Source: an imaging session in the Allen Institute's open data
# A motor cortex neuron that fired plenty but never came under better control

For 29 minutes, one excitatory neuron in a mouse's motor cortex controlled the animal's water supply. A burst of a second or so was enough to bring a spout to the mouth. The neuron could do far more than that. At times it fired in trains of bursts, the longest lasting almost half a minute. But the task would not start a trial until the cell fell quiet, so these trains ran their course between trials and only delayed the next chance of water. During trials the same cell was often nearly silent, and the mouse did about as well as the neuron's resting activity would have done unaided.

The surrounding circuit still followed the task closely. Some of its cells marked the start of a trial, many fell quiet during drinking, and a few carried the last outcome into the next attempt. This session therefore shows a patch of cortex that registers the events of a task without gaining control over the one cell that matters.

## The circuit and the task

The cells lay 125 µm deep in primary motor cortex, in the upper part of layer 2/3, in a female mouse nearly seven months old. Excitatory neurons made the calcium indicator GCaMP6s, which brightens when a cell fires and fades slowly afterwards. Twenty-one cells chosen by the experimenter were followed about 19 times a second. Activity is given as ΔF/F, the rise in fluorescence relative to baseline, so a value of 1 is a doubling. One cell was the conditioned neuron. The other 20, its neighbours in the same field, had no control over the spout.

Each trial began with the spout withdrawing and, 0.18 s later, a tone. Whenever the conditioned neuron was brighter than a threshold, the spout stepped closer, faster for stronger activity. Eleven steps, about 6 mm, within 10 s brought it into the reward position, where a lick released water. It stayed there until the next trial, which could begin only after the neuron had been quiet for half a second. The mouse completed 113 trials, and the cells were also recorded for 3.4 minutes of rest beforehand. How much earlier training she had is not recorded.

In published work with this task, the conditioned neuron is chosen to be active but only weakly responsive at trial start. Mice typically raise its activity within tens of trials while most other cells change little. Hit rate rises by about 23% by trial 40, and local connections change with learning (Daie and colleagues, 2026, preprint).

This session had an unusual addition. Every trial, rewarded or not, was followed by a pulse of blue light, typically 2.5 s long, during which the microscope saw nothing. Each pulse lasted one fifth as long as the unlit part of the previous trial cycle, so light filled a steady 17% of the session. The records call it photostimulation but do not state its purpose.

## What the cells did

### 1. The conditioned neuron produced two thirds of its output in bouts between trials

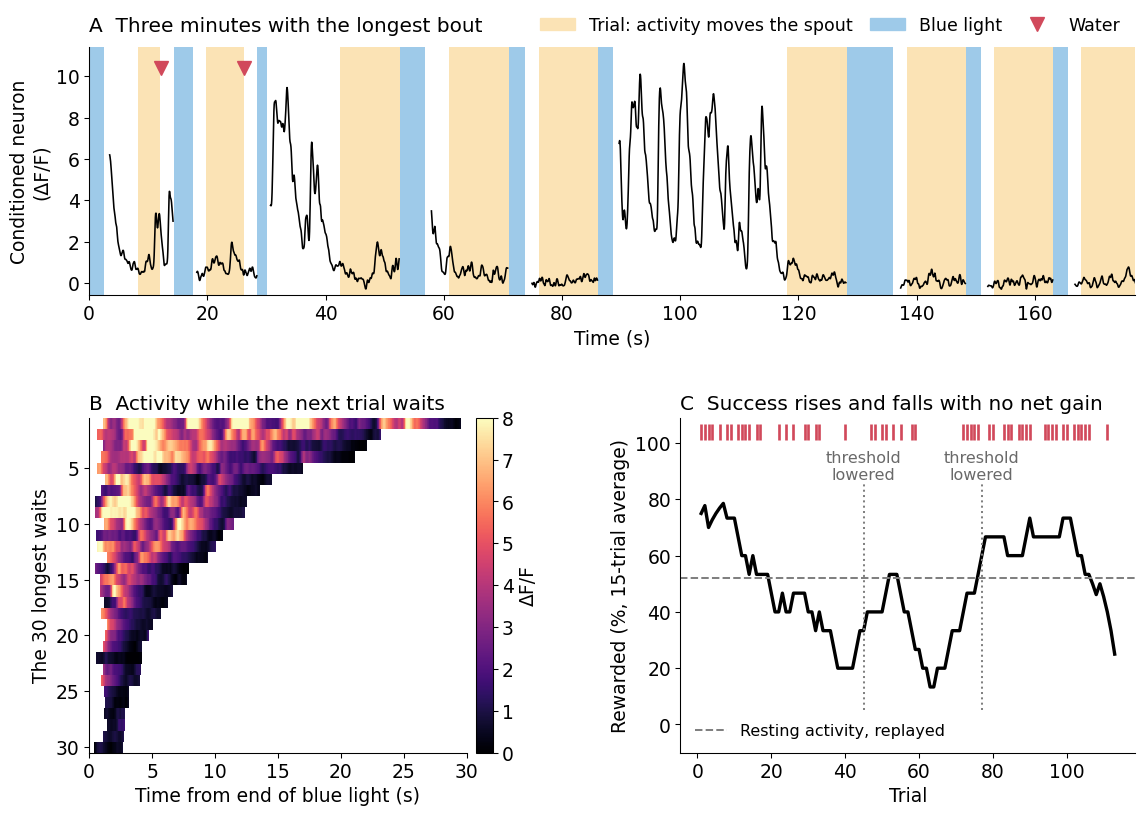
The next tone usually came 2.3 s after the light ended. On 19 occasions the conditioned neuron kept the mouse waiting for more than 5 s, with a median of 11.5 s and a maximum of 29.5 s (panels A and B). These bouts held one to nine bursts, typically three, which came about every 2.6 s, before the previous burst had faded. Fluorescence built to a median peak of 7.1, against 3.4 on rewarded trials. The individual bursts were of similar size in the two settings, so repetition made the difference.

The bouts took up 17% of the visible time but held 65% of the neuron's above-threshold signal. The periods when it could move the spout took up 62% of the time and held 19%. The signal spent in bouts equalled that of about 220 typical successful trials, four times the number of rewards the mouse earned. Eleven bouts followed rewards and eight followed misses. They were as tall late in the session as early.

The rules of the task explain most of this imbalance. A trial ends soon after the cell becomes active, and the next cannot start until it stops, so trials collect the silences and the waits collect the bouts. The cell averaged 1.1 both at rest and over the whole task, and at rest it had long active episodes of its own, lasting about 9, 11 and 20 s. Its resting activity, passed through an approximation of the same rules, put about half of its signal into long waits and a fifth into trials.

What started the bouts is less clear. Only three continued activity from before the light. The other 16 arose from a quiet cell during the light or just after it. When the neuron was quiet at the end of a trial, it was strongly active after the light in 8 of 54 misses (15%) and 8 of 26 successes (31%). Over a similar interval without light, it made that transition 15% of the time at rest but only about 6% of the time within trials. Longer pulses did not produce more activity. The end of a trial may simply return the cell to its resting habits, although a push from the light cannot be excluded. What sustains a bout is unknown. Input tied to a repeated action such as grooming is one guess.

### 2. The neuron did not come under better control

The mouse earned water on 55 of 113 trials, or 49%. She succeeded on seven of the first ten but only three of trials 31 to 40, by which time mice have usually improved. Success later recovered, leaving no trend across the session (panel C above). The experimenter lowered the threshold twice, and the three resulting stages gave 48%, 41% and 57% success. The first lowering did little more than offset a gradual dimming of the cell. Successful trials became slower, from a median of 3.3 s in the first stage to 5.3 s in the last.

The neuron's resting activity, under the same approximate rules, would have won about 52% of trials. That estimate rests on only about a dozen trials' worth of rest and ranges from 30% to 62% under different assumptions. Burst rates tell the same story. Starting from quiet, the cell burst 4.7 times a minute at rest, and 3.9, 2.6 and 4.7 times a minute during trials in the three stages.

Performance did have slow swings. One run of 12 misses was longer than shuffled trial orders readily produce (p = 0.01), and it was followed at once by five successes. The mouse also knew what the spout was for, typically licking within a tenth of a second of its arrival. She seems to have drifted in and out of states that favoured bursts, without those states becoming more common.

One possible reason is that most of the cell's firing went unrewarded, which would give a reward-driven learning rule poor material to work with. Another is the light. A similar schedule, blue light for 20% of the time, has been used to switch on an inhibitor of CaMKII, an enzyme needed for synaptic strengthening (Widmer, O'Toole and Keller, 2022). This mouse had received two injections of unrecorded content. That plasticity was being blocked here is only a guess, and with light after every trial the session has no control that could test it.

### 3. The same neuron kept different company inside and outside trials

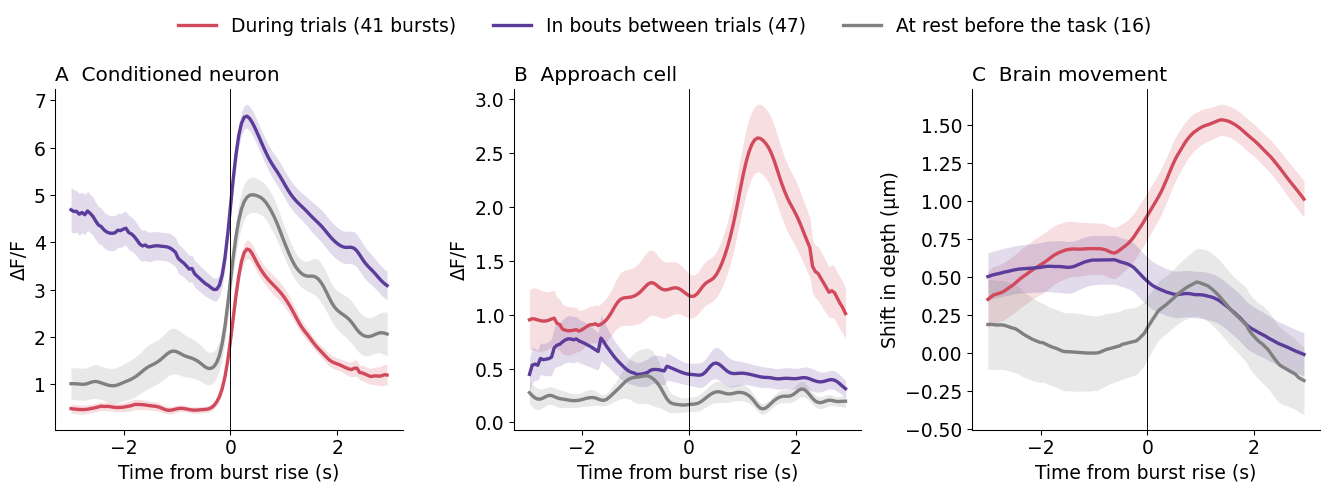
One neighbour, here called the approach cell, was active as the spout came in. During trials it peaked about 1 s after the conditioned neuron's peak, and about a quarter of a second after water arrived. Seen only in trials, it would look like a downstream target of the conditioned neuron.

Outside trials the link disappeared. At comparably high levels of conditioned-neuron activity, the approach cell averaged 1.7 on rewarded trials, 0.5 in bouts and 0.2 at rest (trials against bouts, p < 0.001). The correlation between the two cells was 0.34 in trials, 0.11 between trials and 0.09 at rest. Even the tallest bursts within bouts failed to recruit it, so the conditioned neuron's firing alone is not enough to drive it.

The brain's own movement showed the same split. The brain shifts by micrometres when a head-fixed mouse moves (Ryan and colleagues, 2020), which makes the shift a rough sign of body movement. At those same high activity levels, the tissue was displaced in depth by 1.2 µm on rewarded trials and by 0.2 µm in bouts. It averaged 0.1 µm on missed trials. Bouts did begin with some displacement, about 0.8 µm, but this vanished after the first few seconds while the neuron kept firing. The neuron's large signals are therefore not a product of the tissue moving.

The approach cell also rose with spout position when the conditioned neuron was quiet, from 0.3 with the spout far away to 1.35 with it near. It might sense the spout, but brain movement predicted it better than the spout did, explaining 25% against 16% of its variance on held-out trials. Its late peak probably arises through the animal: the neuron bursts, the spout advances, the mouse moves to meet it, and the approach cell fires with that movement. If so, the apparatus itself created part of the correlation between these two cells. It cannot have created all of the difference between settings, because in trials the approach cell was already raised before the burst, at 1.2 against 0.5 in bouts (panel B). Bursts in trials may tend to come when the mouse is already moving.

### 4. Trial onset reached the conditioned neuron early but weakly

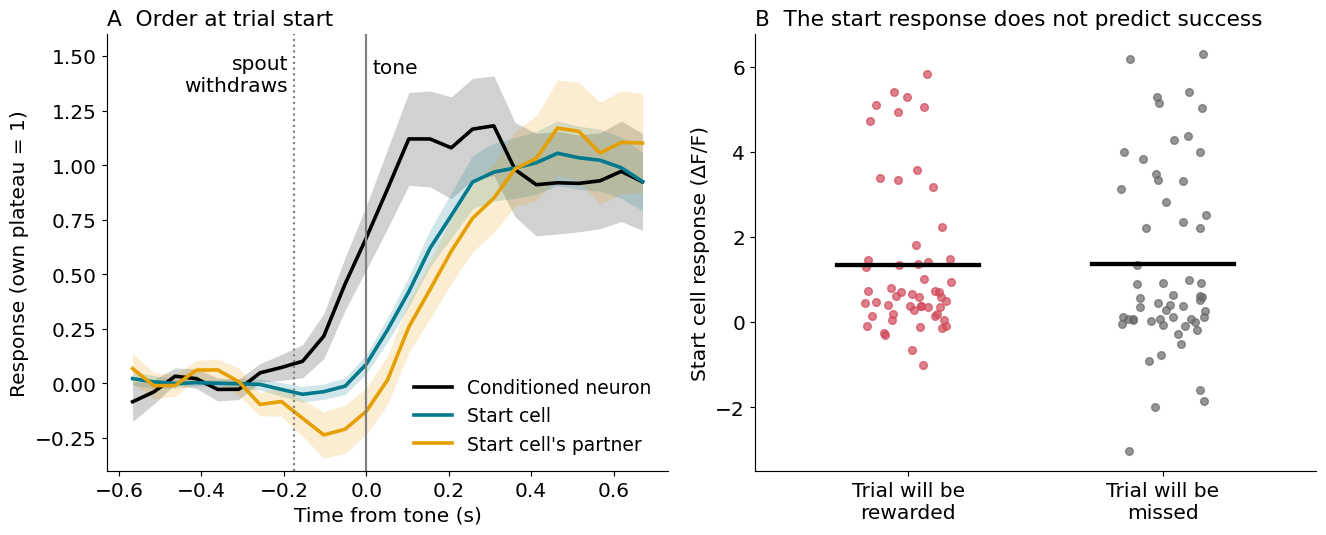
Eight of the 21 cells became more active at the start of a trial, and one less so, compared with randomly shifted start times. The brain also shifted by about 0.8 µm over the next two seconds, so some of this activity may accompany the mouse's own movement. The strongest responder, the start cell, rose by 1.35 on average. Its response was uneven, exceeding 0.5 on 54% of trials and reaching 5 or more on some. The conditioned neuron rose by only 0.46, perhaps because it was chosen for a weak response, and this did not grow over the session.

The small response came first. The conditioned neuron was halfway up at about the moment of the tone, roughly 0.04 s before it. The start cell reached halfway 0.12 s after the tone, and a partner cell 0.18 s after. The conditioned neuron led the start cell by 0.16 s (95% interval 0.11 to 0.21 s). Its rise began about 0.1 s before the tone, too early for the tone to have started it. It probably follows the sound or touch of the withdrawing spout. Some rise is expected simply because trials begin when this cell is quiet, but that would not produce so sharp a step.

The conditioned neuron's response was larger on trials that would be rewarded, 0.8 against 0.2, as expected of the cell that moves the spout. The start cell's was not. It averaged 1.34 on trials that would be rewarded and 1.36 on trials that would be missed. During the run of 12 misses it was 1.9, so the cortex was still registering new trials. The 20 neighbours together also failed to predict the outcome, either just before the tone or from their response to it.

The published account of this task proposes that learning reroutes preparatory activity, present before the trial begins, towards cells that are active later and drive the conditioned neuron. Here neither the neighbours' state before the tone nor the start cell's strong response showed any sign of being turned into a rewarded burst.

### 5. Drinking quietened many of the sampled cells

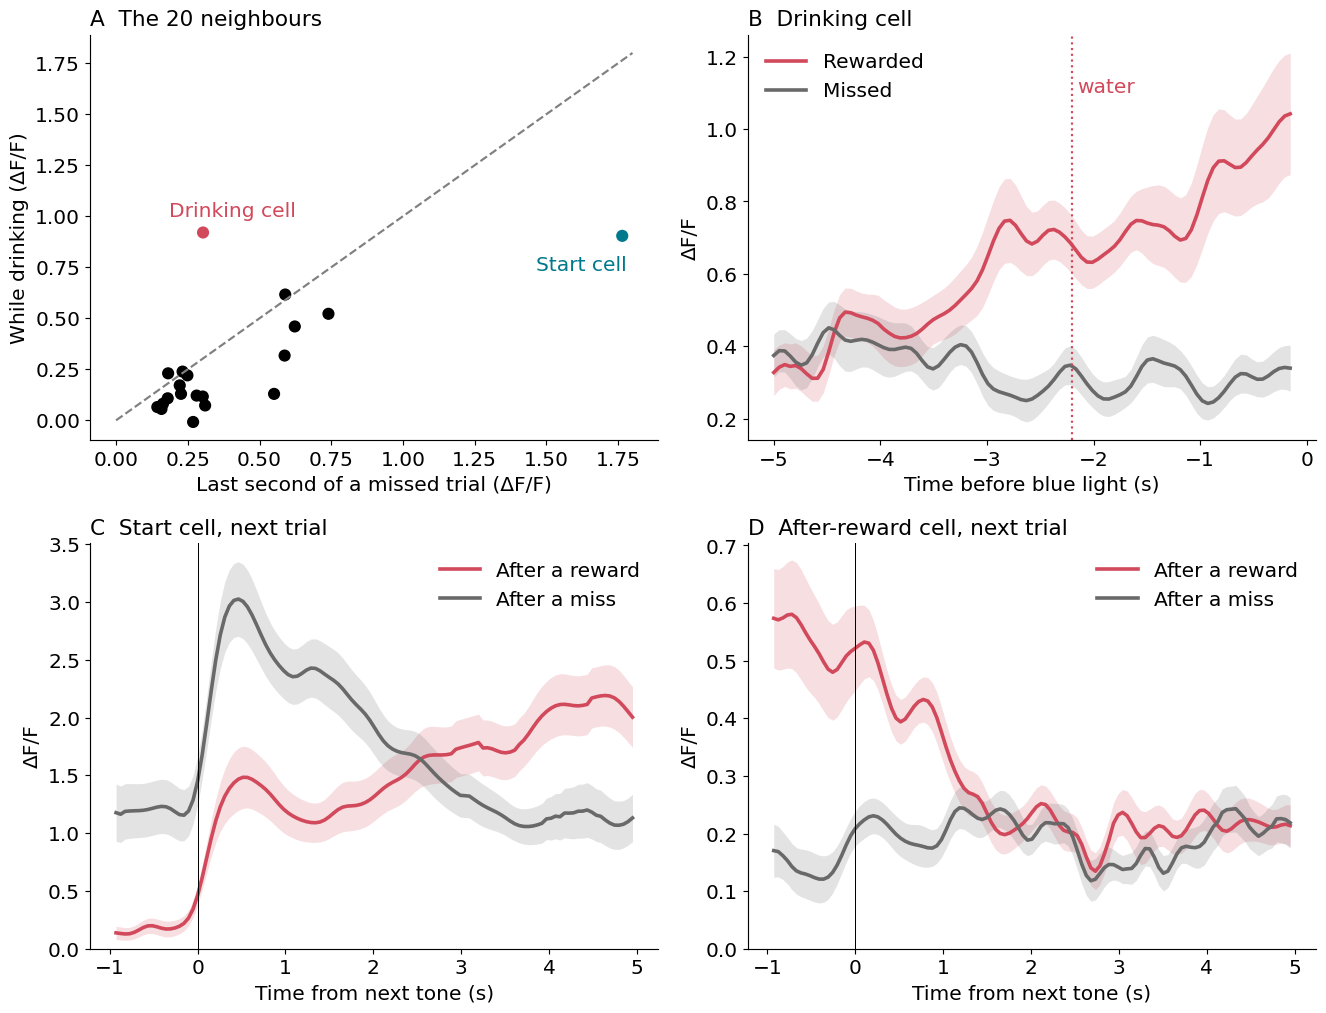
The mouse licked almost eight times a second after water arrived, yet this patch of motor cortex grew quieter. Between the second before water and the second second after it, 13 of the 20 neighbours fell significantly and none rose. This was more than the fading of earlier activity, because 12 neighbours ended up below their level at the end of missed trials (panel A). The median neighbour stood at 0.15 during drinking and 0.27 at the end of a miss. The start cell was halved, from 1.8 to 0.9.

One neighbour clearly went the other way. This drinking cell began to rise about a second before water and reached 0.9 during drinking, three times its level on misses (panel B). Because it started early, it more likely reflects preparing to lick and licking than the taste of water. Together the neighbours distinguished drinking from the end of a miss on 94% of held-out trials.

Ten neighbours remained lower after allowing for brain movement and time in the session, but only five or six did once a dimming shared across the cells was subtracted. That shared part could come from the surrounding mesh of axons and dendrites. One guess is that the quietened cells serve limb or postural movements that stop when the mouse settles to drink, although the brain stayed displaced by about 1 µm while she licked. Active inhibition would look the same, and inhibitory cells were not recorded.

### 6. The last outcome persisted into the next trial

About 6 s after water, and after the blue light had come and gone, three cells still distinguished a reward from a miss. The start cell averaged 0.34 after rewards and 1.35 after misses. Another neighbour, the after-reward cell, showed the reverse, 0.61 against 0.15. The approach cell was also higher after rewards, 0.75 against 0.22. Together the neighbours identified the previous outcome on 73% of held-out trials, better than any time-shifted version of the outcome sequence.

The differences outlasted the next tone (panels C and D above). In the first second of a trial, the start cell reached 2.7 after a miss and 1.3 after a reward, mostly because it began from a higher level. The gap closed within about 2.5 s.

All three differences appeared in both halves of the session, although the after-reward cell weakened. They survived allowance for brain movement, and held when trials with lingering licks or long waits were excluded. Twelve near misses, in which the spout came most of the way but gave no water, resembled other misses: the start cell stood at 1.1 and the after-reward cell at 0.2. Having the spout nearby was therefore not enough. Only after rewards, though, did it wait right at the mouth, and the after-reward cell faded within about 1.5 s of its withdrawal.

Because the effects have opposite signs, neither a general dimming nor a general change in excitability explains them. Each trial began from a state set partly by the previous one. That state could be a neural record of reward, or it could reflect the waiting spout, or swallowing, posture and restlessness, which were not measured.

### 7. Small groups kept their membership from rest to task

Most pairs of cells were almost independent, with a median correlation of 0.03 at rest and 0.05 in trials. The strongest shared pattern accounted for only 15% of the variation during trials. Against this background a few small groups stood out. The start cell and its partner correlated at 0.67 at rest and 0.40 in trials. Three other cells formed a trio, with each pair at 0.37 in trials. The conditioned neuron had one steady companion, at 0.44 at rest and 0.38 in trials, which rose with its bursts during trials without the approach cell's delay. These were not duplicate recordings of one spot, since their frame-to-frame noise was essentially unshared.

Across all 210 pairs, the pattern at rest predicted the pattern in trials (r = 0.54, p < 0.001). The start cell and its partner were already firing together before the task began, so trial onset recruited an existing group. Shared inputs or mutual connections could hold such groups together. The conditioned neuron was only weakly tied to this pair during trials, at 0.13 with each, which may be one reason the start signal did it so little good.

## What this session adds

This is one mouse, one session and 21 hand-picked cells, so the fractions describe this sample and the mechanisms remain proposals. Within those limits, the failure to improve cannot be put down to a neuron unable to fire, or to a cortex that received no news of the task. A cell with ample output sat among cells that signalled trial onset, drinking and the previous outcome. What did not develop in 29 minutes was a reliable way to start a burst in the ten seconds when it counted.

